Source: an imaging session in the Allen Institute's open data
# Flash cells, gap cells and a wandering eye: deep visual cortex on its first day with new pictures

In this patch of mouse primary visual cortex, the active excitatory neurons take turns. Two thirds of them are driven by pictures, and most of those answer mainly to one picture. Another fifth do the opposite: each picture cuts their combined activity within about a tenth of a second, and they recover during the blank that follows.

The two groups are also tied to the animal's actions. Many of the cells that fire to pictures depend on where the eye is pointing, more than on running speed or pupil size. The cells that fire between pictures lose most of their activity when the mouse stands still or stops to lick. The mouse also gave up its task after 37 minutes, which revealed a third thing. The circuit went on identifying pictures as well as ever, but it marked a change of picture much less strongly.

## The circuit and the experiment

Primary visual cortex receives signals from the eye by way of the thalamus, mainly in layer 4. Layer 5, just beneath, sends output to other cortical areas and to targets below the cortex. This recording was made 375 µm deep, roughly where the two layers meet, in a field of about 350 by 400 µm. Two-photon imaging followed 162 excitatory cell outlines, called cells here, carrying the calcium indicator GCaMP6f; neurons that stayed silent would have been missed. "Activity" means the summed size of the calcium events inferred from their fluorescence, a measure that favours bursts over single spikes.

The mouse, a 140-day-old female, was head-fixed on a running disc. For an hour, a natural picture flashed for 250 ms every 750 ms, with grey in between. The same picture repeated until it changed to another, and a prompt lick at the change earned water. On 146 occasions a flash was left out. Five minutes of grey came before and after the task, and a 30-second film was shown ten times at the end. The mouse knew the task but had never seen these eight pictures.

Up to her last reward she caught 94 of 133 changes (71%), with a median delay of 0.58 s. She was impulsive, licking at 20% of comparable repeats and at 7 of the 17 scheduled as sham changes. She then ignored all 132 remaining changes, though she still ran most of the time. All measurements below come from this one session. Other work and guesses are marked as such.

## 1. Two populations fire in alternation

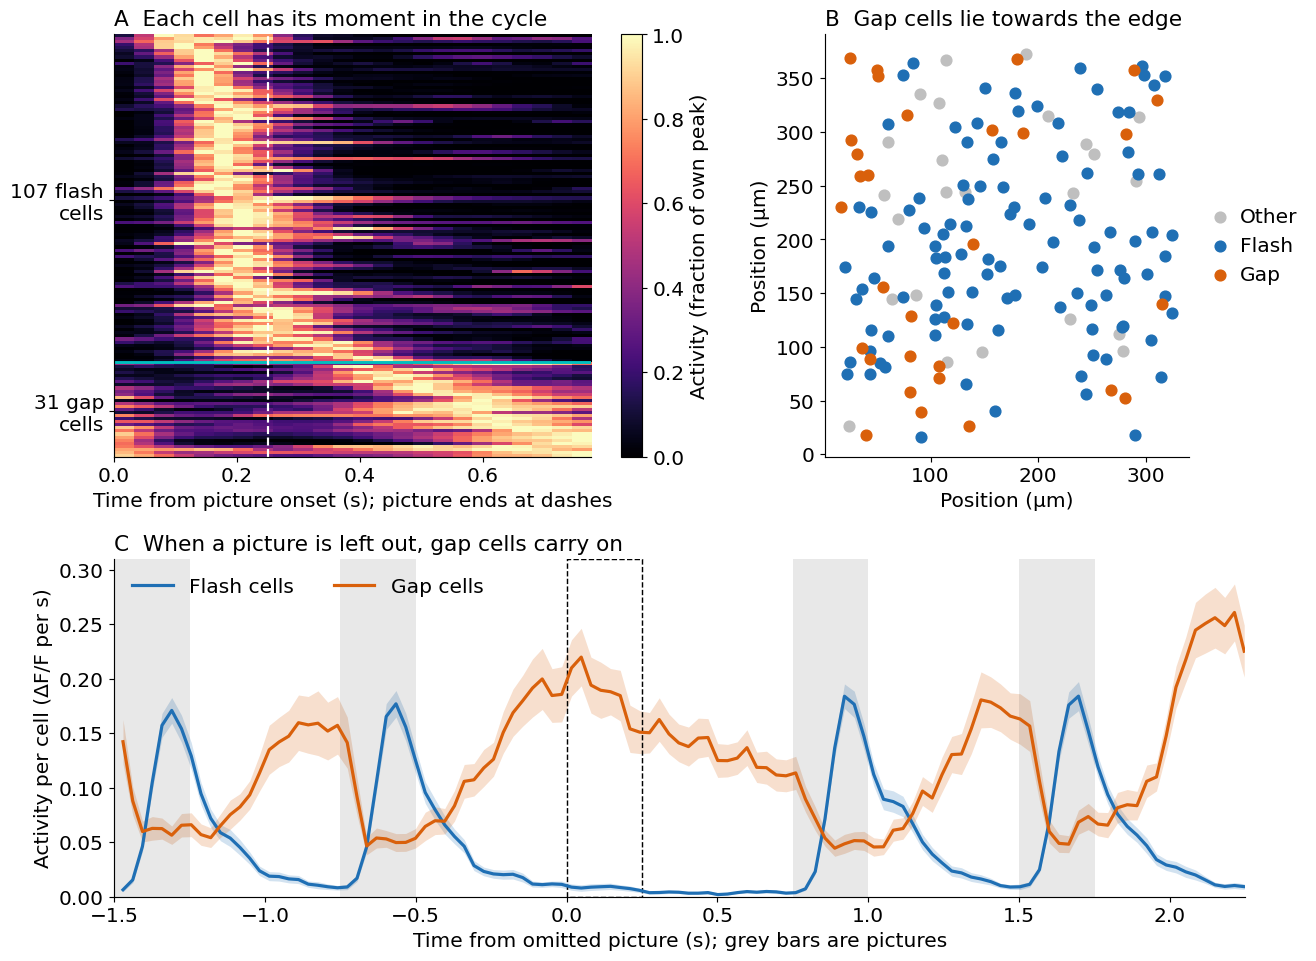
Of the 162 cells, 107 were reliably more active during the picture than late in the grey interval. I call them flash cells. Their activity began to rise about 80 ms after picture onset and peaked near 180 ms. They were selective and sparing: in 73 of them, no second picture drew even half the response to the favourite, and an average flash evoked a detectable event in only 5% of them. Even so, the whole population identified the picture on 85% of single flashes held out for testing, against 12.5% by chance. Such sparse coding is the standard result for this task.

Another 31 cells (19%), the gap cells, had the reverse rhythm. Their pooled activity fell by about 70% within 110 ms of picture onset, stayed low while the picture was on, and climbed back to a plateau about 350 ms after it ended. They produced 34% of all activity during the task and 68% of the activity late in each interval. Five of them supplied half of the group's output, while the median gap cell had a detectable event in only 3% of gaps. They were more broadly tuned than flash cells, with a second-best picture giving a median 77% of the best response, against 39%.

The rhythm belongs to the cells themselves. Each cell's balance between picture and gap was nearly identical in separate halves of the trials (correlation 0.94). In 24 of the 31, the late timing was also evident in the large rises of raw fluorescence, with no correction for the glow of the surrounding tissue. The two groups may nonetheless be ends of a continuum, since some cells peaked at intermediate times.

During the long grey periods, gap cells were 14 times as active as flash cells and produced 73% of all activity. This suggests a simple mechanism. The busiest gap cells probably sit close to firing threshold, and nearly every picture recruits enough local inhibition to push them below it. Flash cells probably rest further from threshold and need a well-matched picture to fire. Inhibition itself was not recorded.

## 2. Gap activity carries on through a missing picture

Activity that climbs just before each flash looks like anticipation, and the omitted flashes test that reading. When a picture failed to appear, gap cells as a group were 3.4 times as active as during a real one. But they had not increased their firing. Their activity, in the units of the figure, was 0.19 just before the picture was due and 0.17 when it should have been on. It then sagged to 0.12, about their average on a prolonged grey screen. The group escaped the suppression that a picture would have caused.

That escape was clear in 13 of the 31 cells, which supplied 70% of the group's activity. About half of the gap cells faded to less than half their usual gap activity as the grey went on. These may be giving a passing response to the picture's end, so gap cells are probably not all of one kind.

Only one of the 162 cells significantly exceeded its own preceding activity during omissions. It fired on 75 of the 146, and its fluorescence rose by 33% on average, against 7% in an ordinary gap. Even this cell started about 0.2 s before the picture was due, when nothing unexpected had yet happened. Slow recovery from inhibition would explain it without any prediction. Electrical recordings in the same task likewise found that firing in visual cortex passes through an omission without interruption (Science Advances 2025, PMC12094227).

The gap did hold a trace of the past. Population activity 250 to 500 ms after a picture had gone still identified it on 36% of flashes. One exceptionally active gap cell fired about 25 times more after its best picture than after its worst. So the recovery depends on what was just seen, perhaps through rebound or responses to the picture's disappearance.

## 3. Eye position shapes how strongly many flash cells answer

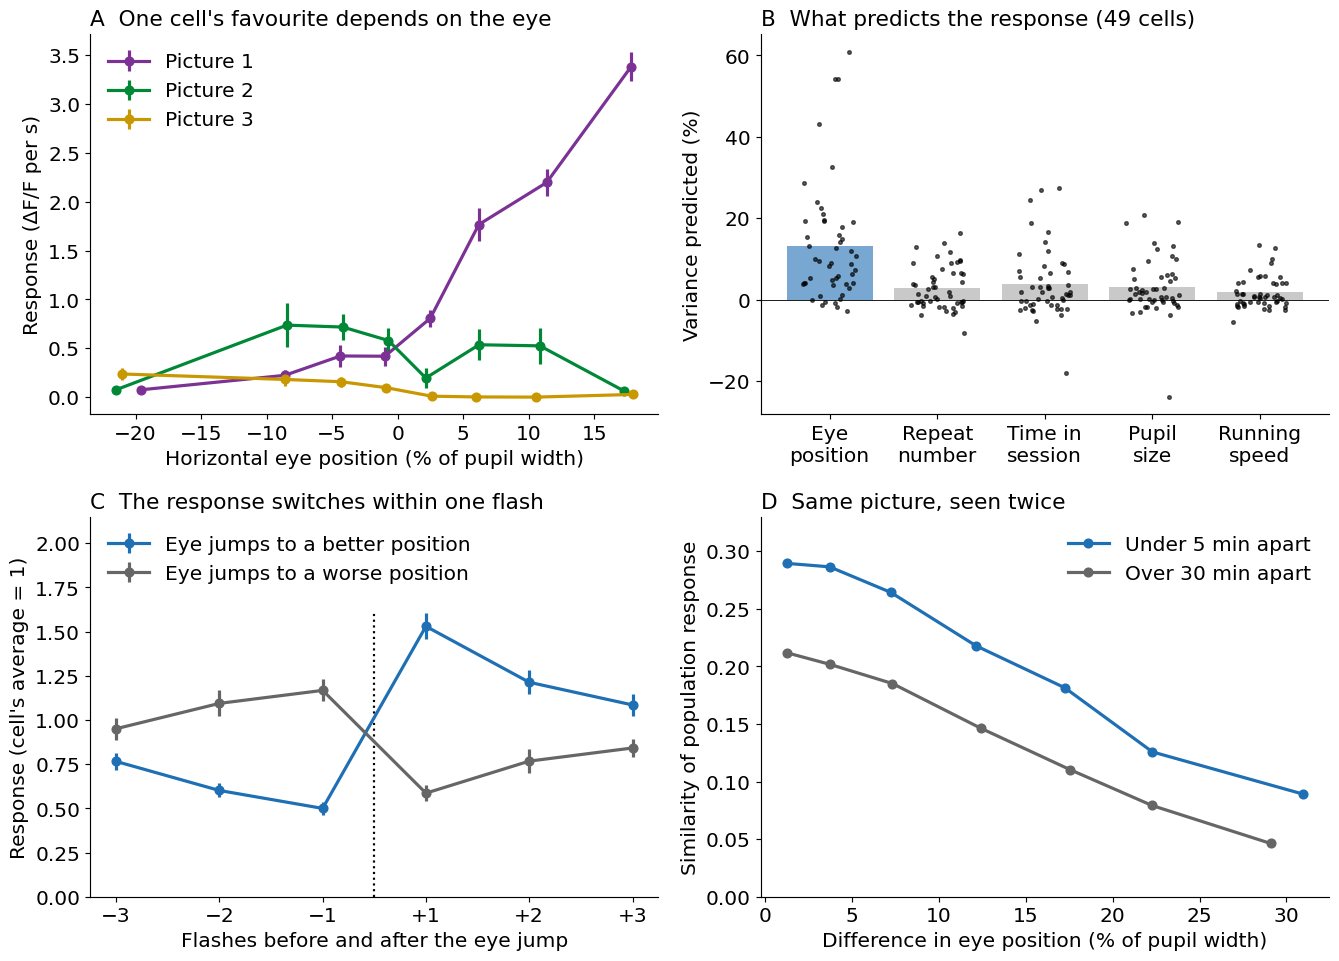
A head-fixed mouse still moves its eyes. This one made about ten sideways shifts a minute, and her eye ranged over about 40% of the width of her pupil. For some cells these movements mattered greatly. The cell in panel A, one of the clearest cases, responded to one picture about 40 times more strongly at one end of the range than at the other. Its favourite picture changed as the eye moved.

Among the 49 flash cells active enough to test, eye position predicted on average 13% of the flash-to-flash variance in the response to the favourite picture, and 61% in the best case, on held-out trials. Time in the session predicted 4%, pupil size 3%, the number of repeats 3% and running speed 2%. Eye position itself varied with running speed (correlation 0.44). But with the other factors accounted for, 27 of the 49 cells still depended on it, 17 favouring one direction and 10 the other.

The effect was immediate. Across 476 eye shifts that fell between two flashes of the same picture, the responses of eye-sensitive cells tripled when the eye moved towards a cell's better position and halved when it moved away. Better and worse were defined from other trials. Slow drift of the microscope cannot do that. Even with all 49 cells included and the mouse running throughout, responses roughly doubled or halved.

The likely mechanism is retinal. Each cell views a small part of the scene, and a turn of the eye slides different content into that window. A general signal about eye position, or a movement artefact, should act alike for all pictures, and this effect did not. For any one picture, the population's activity revealed where the eye was pointing (correlation 0.71), but the same readout failed on the other pictures (correlation near zero).

As a result, the population has no single pattern for a picture. Two responses to the same picture, minutes apart and with the eye in the same place, correlated at 0.29. A gap of more than half an hour lowered this to 0.21. A large difference in eye position lowered it to 0.09. Behavioural variation is known to contribute to apparent drift in cortical codes (eLife 2022, PMC9481246). Here an eye shift of typical size altered the code about as much as the passage of half an hour, and a large one altered it much more.

## 4. The change signal shrinks when the mouse quits

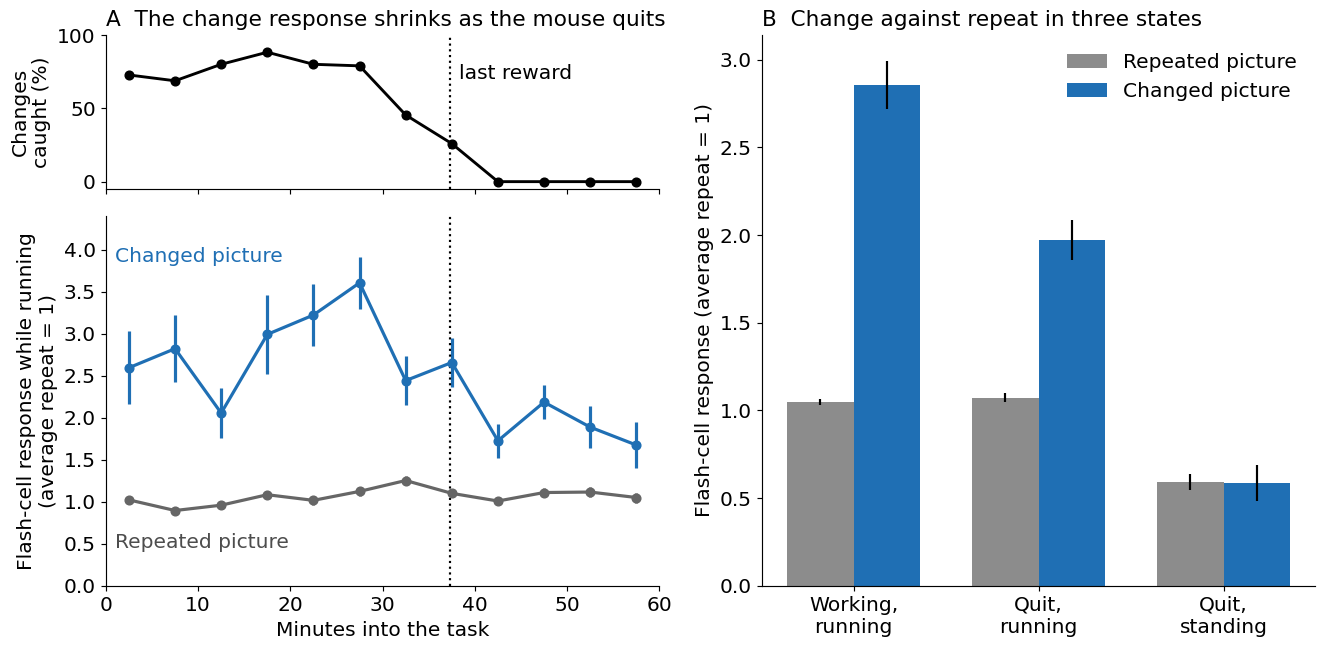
While the mouse was working, flash cells responded 2.6 times as strongly to a picture that had just changed as to the same picture after several repeats (1.9 times in fluorescence itself). The preference was present in 101 of the 107 cells. Late in the session, when no licking interfered, the response declined to its steady level over about six flashes, or four seconds. Modelling of this task suggests that synapses weakened by recent use could supply such a short memory (PLoS Computational Biology 2021, PMC8480767).

This contrast was not fixed. After the mouse quit, the response to changes fell by 42% while the response to repeats fell by only 5%. Picture identity survived intact: the population named the new picture on 92% of changes both before and after.

Running explains part of the loss. With running flashes alone, the ratio of change to repeat still fell, from 2.7 (95% interval 2.4 to 2.9) to 1.8 (1.6 to 2.0). When the mouse stood still, the response to repeats roughly halved and the preference for changes could no longer be detected: the ratio was 1.0 (0.7 to 1.3), from only 29 changes. Standing also narrowed the pupil and moved the eye, but repeat responses remained halved within a matched range of eye positions. Running is well known to raise visual responses, although the interneuron circuit responsible is disputed (eLife 2016, PMC5030095).

The loss after quitting persisted when eye position and the number of preceding repeats were matched. Drowsiness is an unlikely cause, since the pupil was slightly wider afterwards. Nor was the larger early response a by-product of licking. It was present within 190 ms, well before the lick, and repeats that provoked a mistaken lick drew an ordinary response (1.03 times the usual).

My guess is that adaptation determines which inputs are fresh, and that feedback or neuromodulation amplifies those fresh inputs when the animal is alert and working. Two things limit this reading. The mouse quit only once, so satiety or fading novelty could contribute. And during the working period, caught changes drew no reliably larger response than missed ones once picture, time and state were taken into account.

## 5. Gap cells skip a beat when the mouse stops running

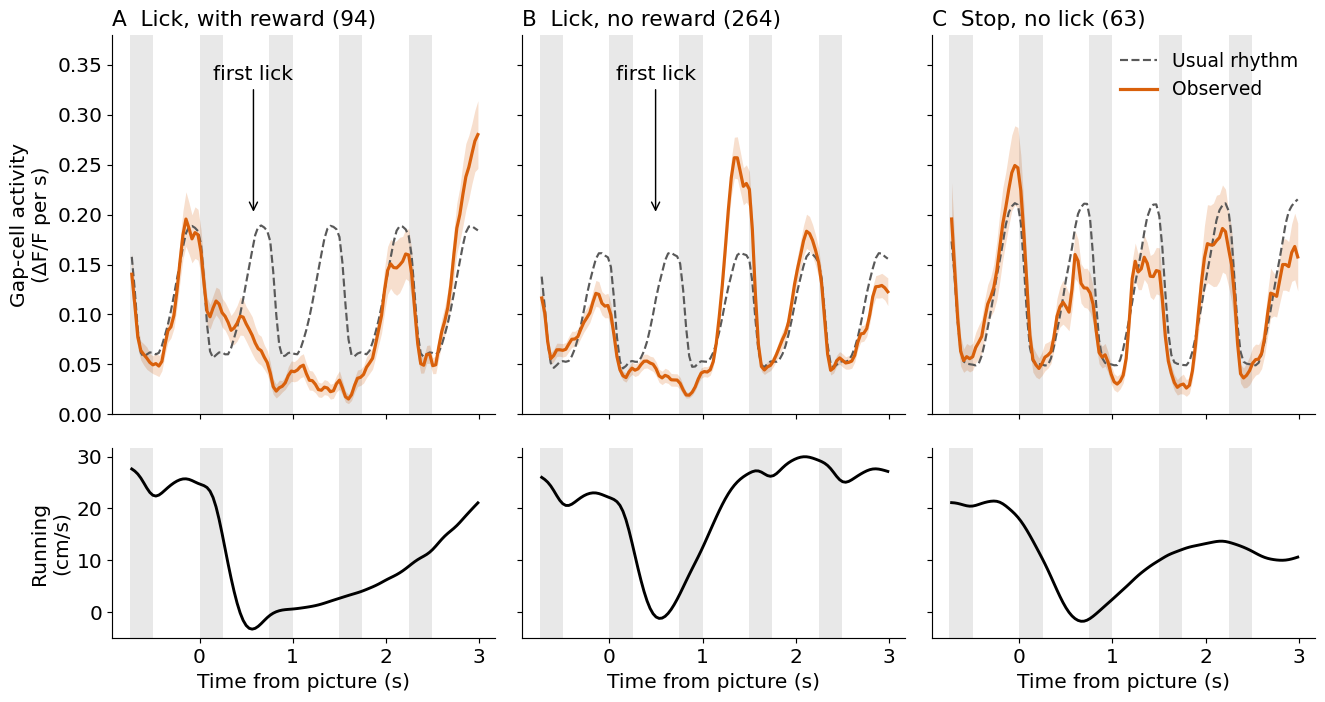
After a caught change, the gap cells' usual recovery failed to arrive. Their pooled activity was 36% of normal in the first gap and 15% in the second, as the mouse drank. It was near normal again by the third. Of the 31 cells, 29 were reduced.

Neither the new picture nor the water was needed. In 264 unrewarded licking bouts at repeated pictures, gap activity fell to 23% of normal, then overshot to 157% one cycle later as the mouse ran on. Changes that the mouse ignored after quitting left it at 107%. Flash cells were affected less, keeping 65 to 83% of their usual response on the flash after the lick.

Licking shifts the brain sideways by a few micrometres, but this does not explain the silence. Gap activity fell to 21% in the third of bouts with the least displacement, and stayed at 88% during large displacements without licking. Movement in depth was not measured.

Stopping explains much more, because this mouse nearly always braked before she licked. Braking without a lick lowered gap activity to 66%, or to 46% on the few occasions while she was working. When she stood still after quitting, with no licking at all, it was only 33% of normal. Even on the final grey screen, gap cells were 29% as active during standing as during running. By contrast, the 15 licks made without stopping showed no clear suppression. These figures mainly describe the busiest gap cells, and a few quieter ones fired more when she stood.

Most of the gap cells' output therefore depends on running, or on the arousal that comes with it, and licking may deepen the pause. Cells held near threshold by background input should be especially sensitive to any withdrawal of that input, and a brief loss of movement-related drive, perhaps with added inhibition, could be enough.

## 6. Responses to repeated pictures hold up over the hour

Novel pictures are known to drive excitatory cells in the upper layers more strongly than familiar ones (eLife 2020, PMC7043888). One might therefore expect responses to fade during this first hour of exposure. For repeated pictures, they did not. With the mouse running, flash cells were 15% more active in the last quarter of an hour than in the first, a rise too uncertain to distinguish from no change. Their responses to changes did fall, by 28% between the same periods, but by then the mouse had quit.

The very first flash of each picture drew, on average, about the same response as later changes during the working period. There was one hint of a brief novelty effect. The first two pictures of the session drew 2.0 and 1.6 times their later responses during their opening flashes, but the other six drew only 0.3 to 0.9 times. That looks more like a reaction to the start of an unfamiliar set than to each new picture. For repeats, the weakening that comes with familiarity may need longer than an hour, or sleep.

Gap cells nearly doubled their activity over the same period. I would not call this learning. Resting fluorescence rose by 12%, the tissue slid about 20 µm sideways, and the gap cells that brightened most tended to gain most. A slow shift of focus could explain some of the growth, and could also hide a modest decline in the flash cells.

## 7. The busiest cells depend on what is shown

During the task, 16 cells produced 57% of all activity. This was not a fixed elite, since only seven of them were among the 16 busiest during the film. The film drove 135 cells reproducibly, and 33 were more than five times as active as in the task.

Two cells were especially striking. Both were almost silent through an hour of pictures, then became about 120 and 390 times as active during the film. The first raised its fluorescence by 300 to 570% at the same moment in all ten showings. Such cells are probably narrowly tuned to a feature, perhaps a motion, that eight still pictures never supplied. Their silence in the task said little about their capacity to respond.

## 8. Picture preferences are intermingled, but gap cells are unevenly spread

Beyond 20 µm, the distance between two cells said nothing about their picture preferences. Pairs shared a favourite 12 to 14% of the time at every distance, about the chance level. Their flash-to-flash fluctuations were weakly local, with correlations of 0.04 at 20 to 50 µm and 0.02 beyond 100 µm. This fits the familiar picture of rodent visual cortex, in which neighbours share some input but differ in tuning. Closer pairs are hard to judge, because 22 outlines shared so much signal with a neighbour that they may be parts of the same neurons. Removing them left 25 gap cells among 140, much the same fraction.

Gap cells, unexpectedly, lay towards the margins. They made up 25 of the 81 outermost cells and only 6 of the 81 innermost, a bias that survived removal of the possible duplicates. Layer 5 neurons are known to have the highest firing rates among excitatory cells in mouse visual cortex (Neuron 2019, PMC6367010). One guess is that the imaging plane cut across the layer boundary, with quiet, selective cells of layer 4 in the centre and tonically active cells of layer 5 at the rim. But gap cells were not significantly larger, and a dim background predicted them as well as position did, so the dimmer rim could have affected which cells were detected. If the guess is right, the alternation seen here is one between the cortex's input layer and its output layer, and each picture briefly interrupts part of that output.

